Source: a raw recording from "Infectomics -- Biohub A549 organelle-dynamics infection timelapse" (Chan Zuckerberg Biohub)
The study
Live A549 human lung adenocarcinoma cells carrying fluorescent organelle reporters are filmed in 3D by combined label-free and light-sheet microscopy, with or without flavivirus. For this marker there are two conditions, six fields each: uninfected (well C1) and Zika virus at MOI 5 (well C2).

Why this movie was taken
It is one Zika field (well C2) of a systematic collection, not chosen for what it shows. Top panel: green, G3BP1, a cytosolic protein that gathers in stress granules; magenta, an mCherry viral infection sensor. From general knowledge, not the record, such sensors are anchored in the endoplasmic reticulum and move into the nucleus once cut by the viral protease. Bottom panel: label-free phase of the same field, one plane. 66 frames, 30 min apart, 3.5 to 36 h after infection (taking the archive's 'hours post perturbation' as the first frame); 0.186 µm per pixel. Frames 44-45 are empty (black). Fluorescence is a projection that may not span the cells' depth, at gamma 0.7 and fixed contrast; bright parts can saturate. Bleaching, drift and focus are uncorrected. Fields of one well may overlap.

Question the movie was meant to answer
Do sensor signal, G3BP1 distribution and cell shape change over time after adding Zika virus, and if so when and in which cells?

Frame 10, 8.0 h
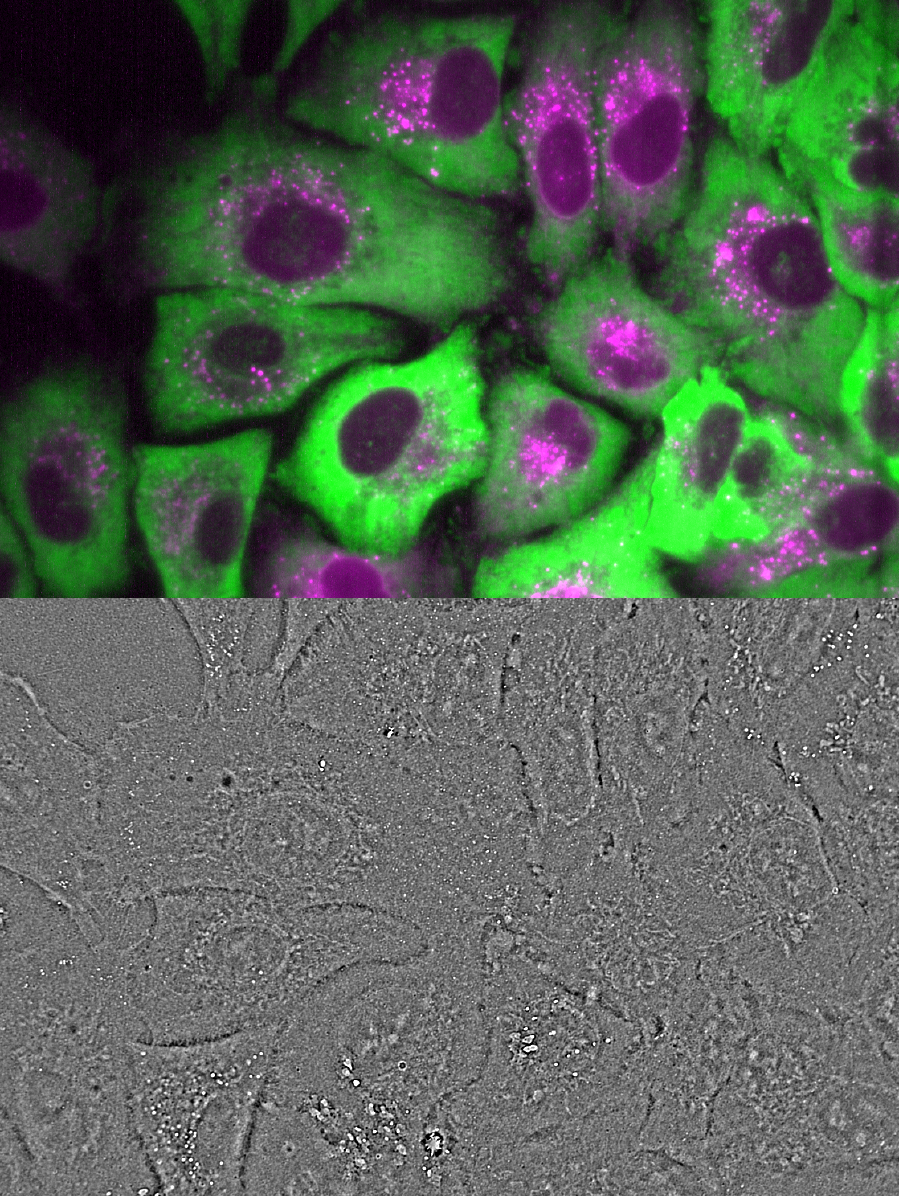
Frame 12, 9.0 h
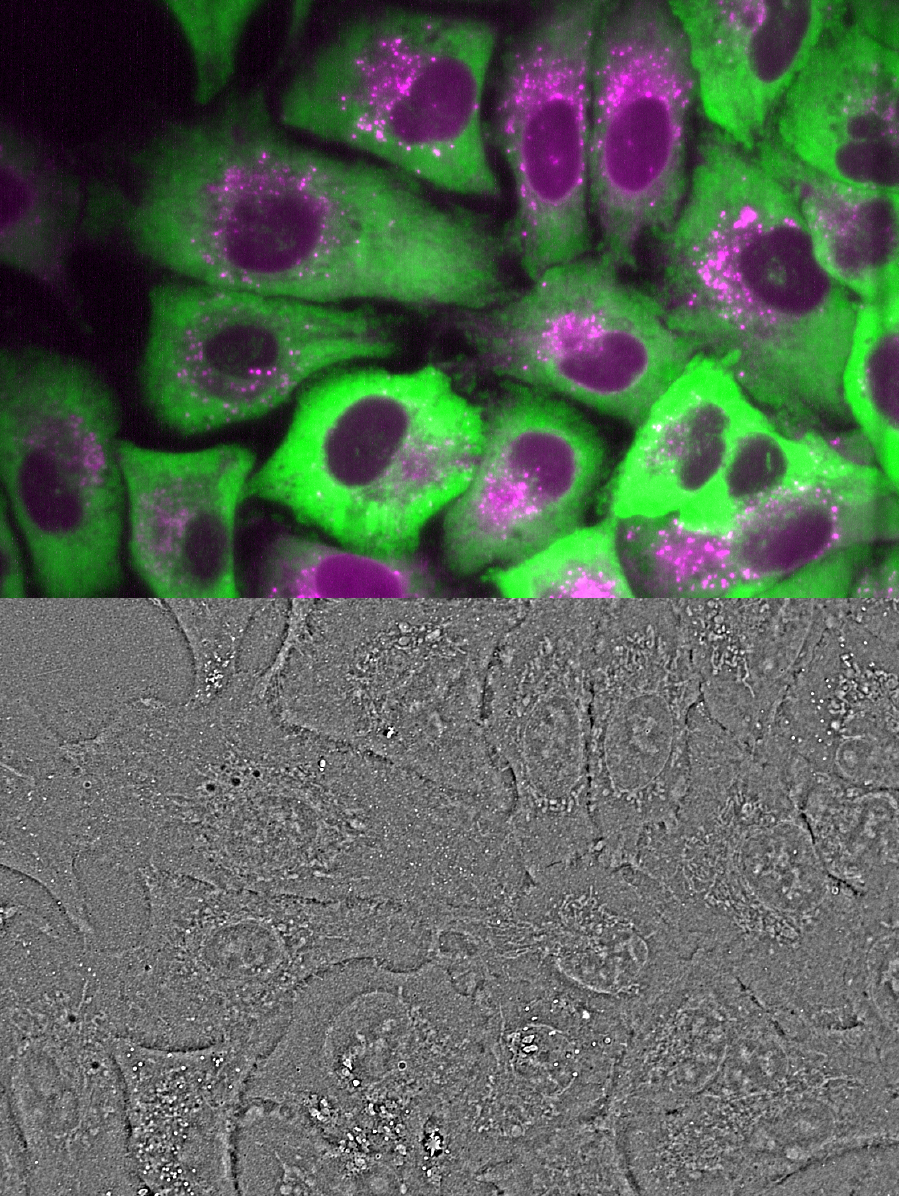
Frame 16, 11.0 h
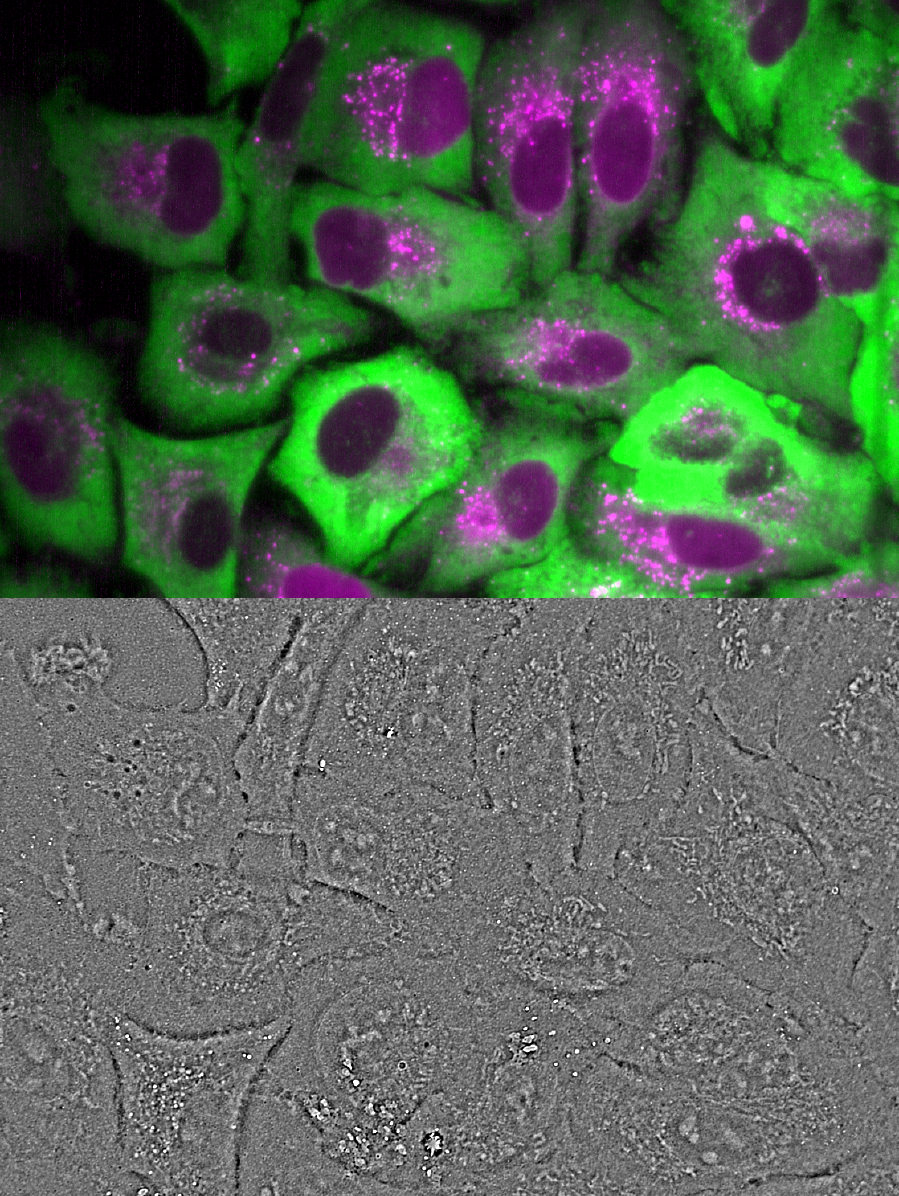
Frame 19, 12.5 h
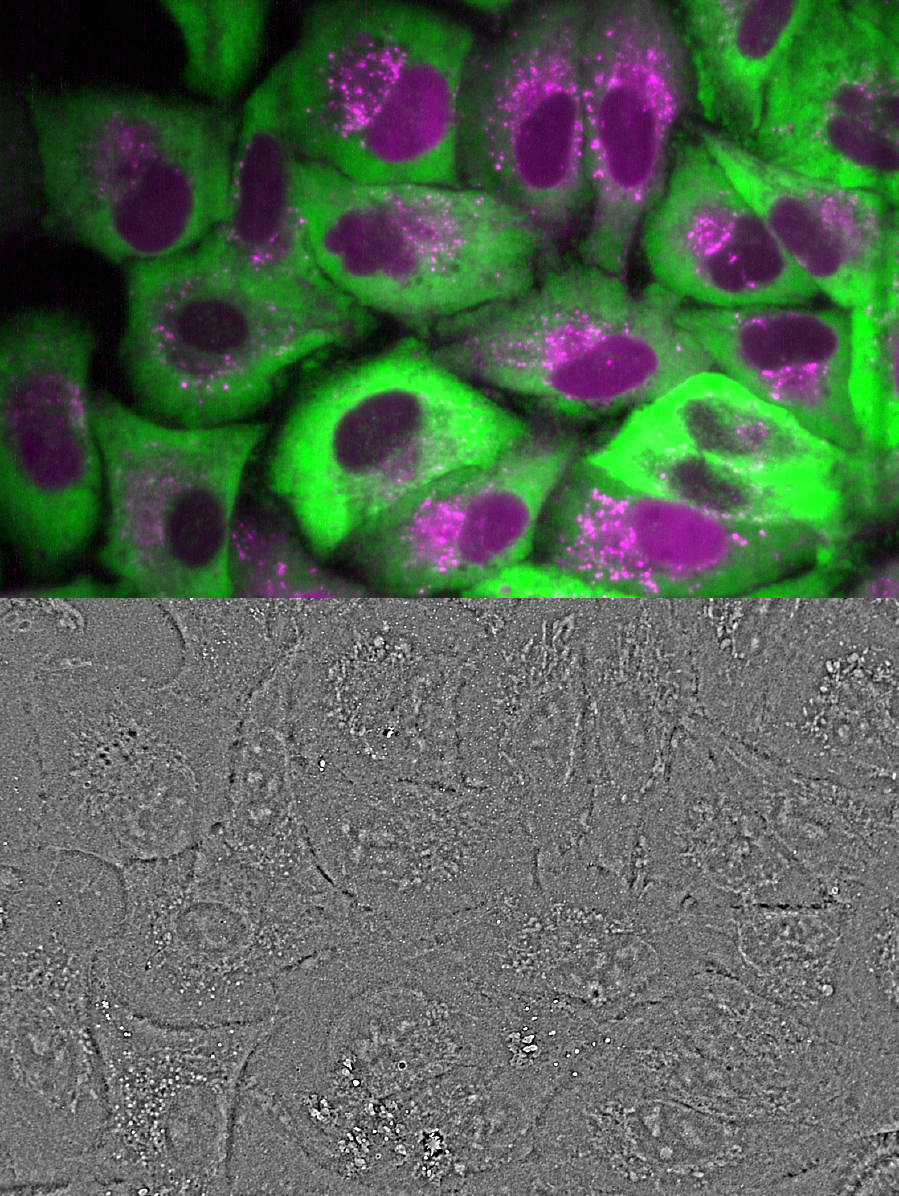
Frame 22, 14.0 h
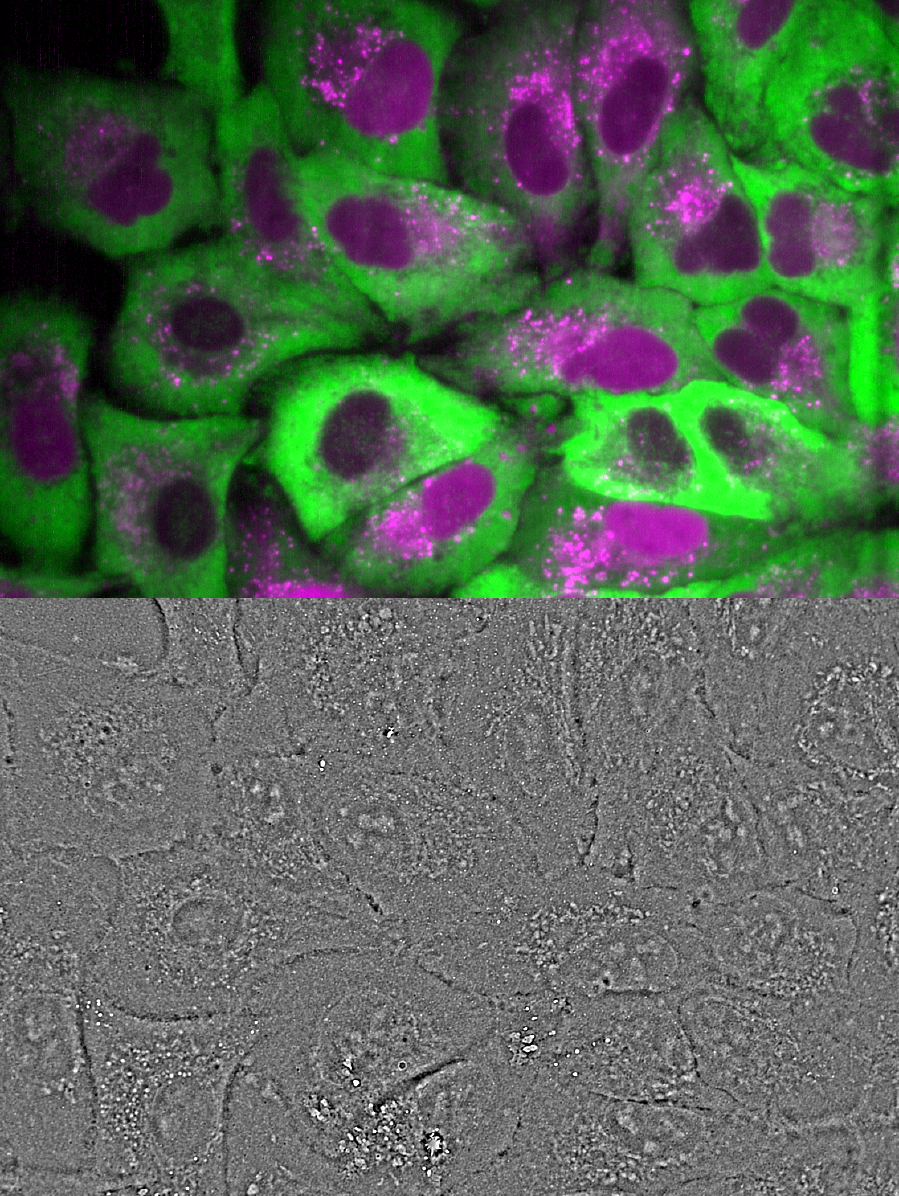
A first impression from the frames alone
Sister cells switch on nuclear sensor in step, hours after birth, with one clearly discordant pair. Frames: the central sisters begin rising together at about 12.5 h and both join the three earliest bright nuclei. The right-hand sisters are dark and lobed at birth, then brighten in parallel up to about 22.5 h. Both open-edge daughters rise unequally. In one high-G3BP1 pair, one sister rises from about 17 h and the other stays dark. Inference: the time to protease activity may be inherited through division, by shared viral genomes or replication sites or by a shared permissive state. The discordant pair could reflect unequal partitioning of a few viral genomes, or infection after division.

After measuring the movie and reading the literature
Infected sister cells brighten together, with one exception
In all 9 sister pairs where both daughters of an early-dividing Zika-exposed cell switched on the infection sensor, they started within 2.5 hours of each other, but unrelated daughters born at about the same time started just as close together, so an inherited start time is not shown; in 1 further pair one daughter switched on while the other stayed dark for as long as it could be followed.

The test that the idea most needs, sisters against unrelated daughters of the same age, came out against an inherited start time; matching for sensor level was not run, and viral genomes were not imaged.

What is seen. In this Zika-infected field several cells divide within 16 hours of virus addition and both daughters can be followed. The central sisters trace almost one curve (13.5 h in both), as do the right-hand sisters (17.5 h in both). The open-edge sisters differ almost twofold in brightness but start within half an hour. One high-G3BP1 pair splits: one nucleus rises nearly threefold from about 17-18 h while its sister stays dark until it nears the frame edge at 24.5 h. A second such pair stays dark in both.

Four other Zika movies add nine pairs (a check failed on a typing error). Of 14 pairs, nine rise in both sisters, three in neither, and two disagree; one of these two is a brief signal after mitosis, so one is clear. In one uninfected movie none of five tracked nuclei rose, though one was noisy. All Zika fields share a well.

What it means. Sisters start closer together than touching unrelated cells (0.83 against 2.17 h, p=0.007). But sisters share a birth time, and onset follows birth by 5-7.5 h in eight of nine pairs. Unrelated daughters born within half an hour are just as close (0.81 h). Restarting the baseline in non-dividing cells produces similar delays, so part is a product of measurement.

Something may remain: after linear correction for birth time sisters are closer (p=0.008), and their fold-rise from 15 to 17 h is more alike (p=0.006), though longer windows give 0.06 and 0.13. On/off agreement does not significantly exceed touching neighbours (12/14 against 21/29, p=0.46).

Could the image processing produce it? The shallow projection and saturation may change brightness and overlap, and so could affect the single split pair; they would not make some nuclei rise in matched pairs while others stay dark. Frame interval limits onset to half an hour.

The simplest account, by inference, is infection before division passed to both daughters born together. Unequal partitioning, later infection or a slow sister could explain the split pair.

The record does not mention sisters. The nearest study opened films protease-released nuclear signal in dengue infection; equal sharing of adenovirus genomes is known. What is left as new is a small sister comparison.

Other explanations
1. Onset time inherited beyond birth time, through shared viral genomes or replication sites (about 20%). For: residual onset and 15-17 h fold-rise are closer in sisters. Against: birth-matched non-sisters are as close in onset. Mechanism untested.
2. Inherited permissive or resistant host state affecting on/off fate (about 25%, may coexist). For: 12 of 14 pairs agree, within-field permutation p=0.014. Against: at 1.4-fold 11 of 14, p=0.07; touching unrelated cells agree in 21 of 29, not significantly fewer (Fisher p=0.46, or 0.23 if P2 is counted as off/off, 13 of 14).
3. The discordant pair: unequal partitioning of few viral genomes, infection of H1 after division at 6 h, or slower onset in H2. One pair cannot separate these.
4. H1 bright only through overlap or spill (about 10%): H1 lies between two bright nuclei and a neighbour later overlaps its cell, but its nucleus is outlined and reaches 4.7 times its ring.
5. Bleaching, drift or display making the synchrony: unlikely; other nuclei stay dark in the same frames.

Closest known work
Nearest opened: PMC9640912 (passages read): ER-anchored NLS reporter cut by flavivirus protease, filmed in dengue-infected U2OS cells; nuclear signal from about 8 h, linear rise, single-cell timing, none in mock. Same reporter principle; dengue, and no sister comparison in the passages returned.
PMC6146703 (passages read): incoming adenovirus genomes attach to mitotic chromosomes and are shared equally between daughters, live. Same idea of inheritance through division; nuclear DNA virus.
Abstracts only, not opened: PMC6039982 (pedigree correlations in A549 cells given a toxin), PMC6418128 (sister-cell transcription correlated and synchronous), PMC8100109 (single-cell poliovirus kinetics).
Left as new: 14 sister pairs measured with a flavivirus sensor, a birth-matched comparison, and one discordant pair. No flavivirus sister comparison was found, but ten short searches do not prove absence.

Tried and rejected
Thresholds 1.4, 1.6 and 2.0: the small mean onset difference holds (0.78, 0.83, 0.94 h), but fate agreement is 11, 12 and 12 of 14 and the discordant set changes: H, G and other2 P2 at 1.4; H and other2 P2 at 1.6; H and other5 P2 at 2.0. Only H is discordant at all three. On/on pairs fall to 8 at 2.0, and two differ by 2.0 and 2.5 h.
Touching neighbours as the control: favours sisters but ignores birth time. Birth-matched non-sisters: sister advantage in onset goes. Linear birth correction: part returns. Baseline restart: shows start-dependence, with no onset found for some cells at late starts.
Mothers before mitosis: E and R flat; C rose in its last two frames (58 to 93); other3 T mother rose from 54 to 80 although both daughters stayed off, and other5 P2 mother was already bright (97, 81), so some mother readings include puncta.
Noisy tracks: other3 T2 early, other5 P2b (its 2.5 h difference is weak), control cA (33 to 97).
B1/B2 look like sisters and both stay dark; their division was not filmed, so not counted. In other2 an adjacent right-hand pair differs in brightness; relation unknown, not counted. The 10-pair test at frames 20-27 failed on missing data and is ignored. Neighbours and pairs were chosen by eye.

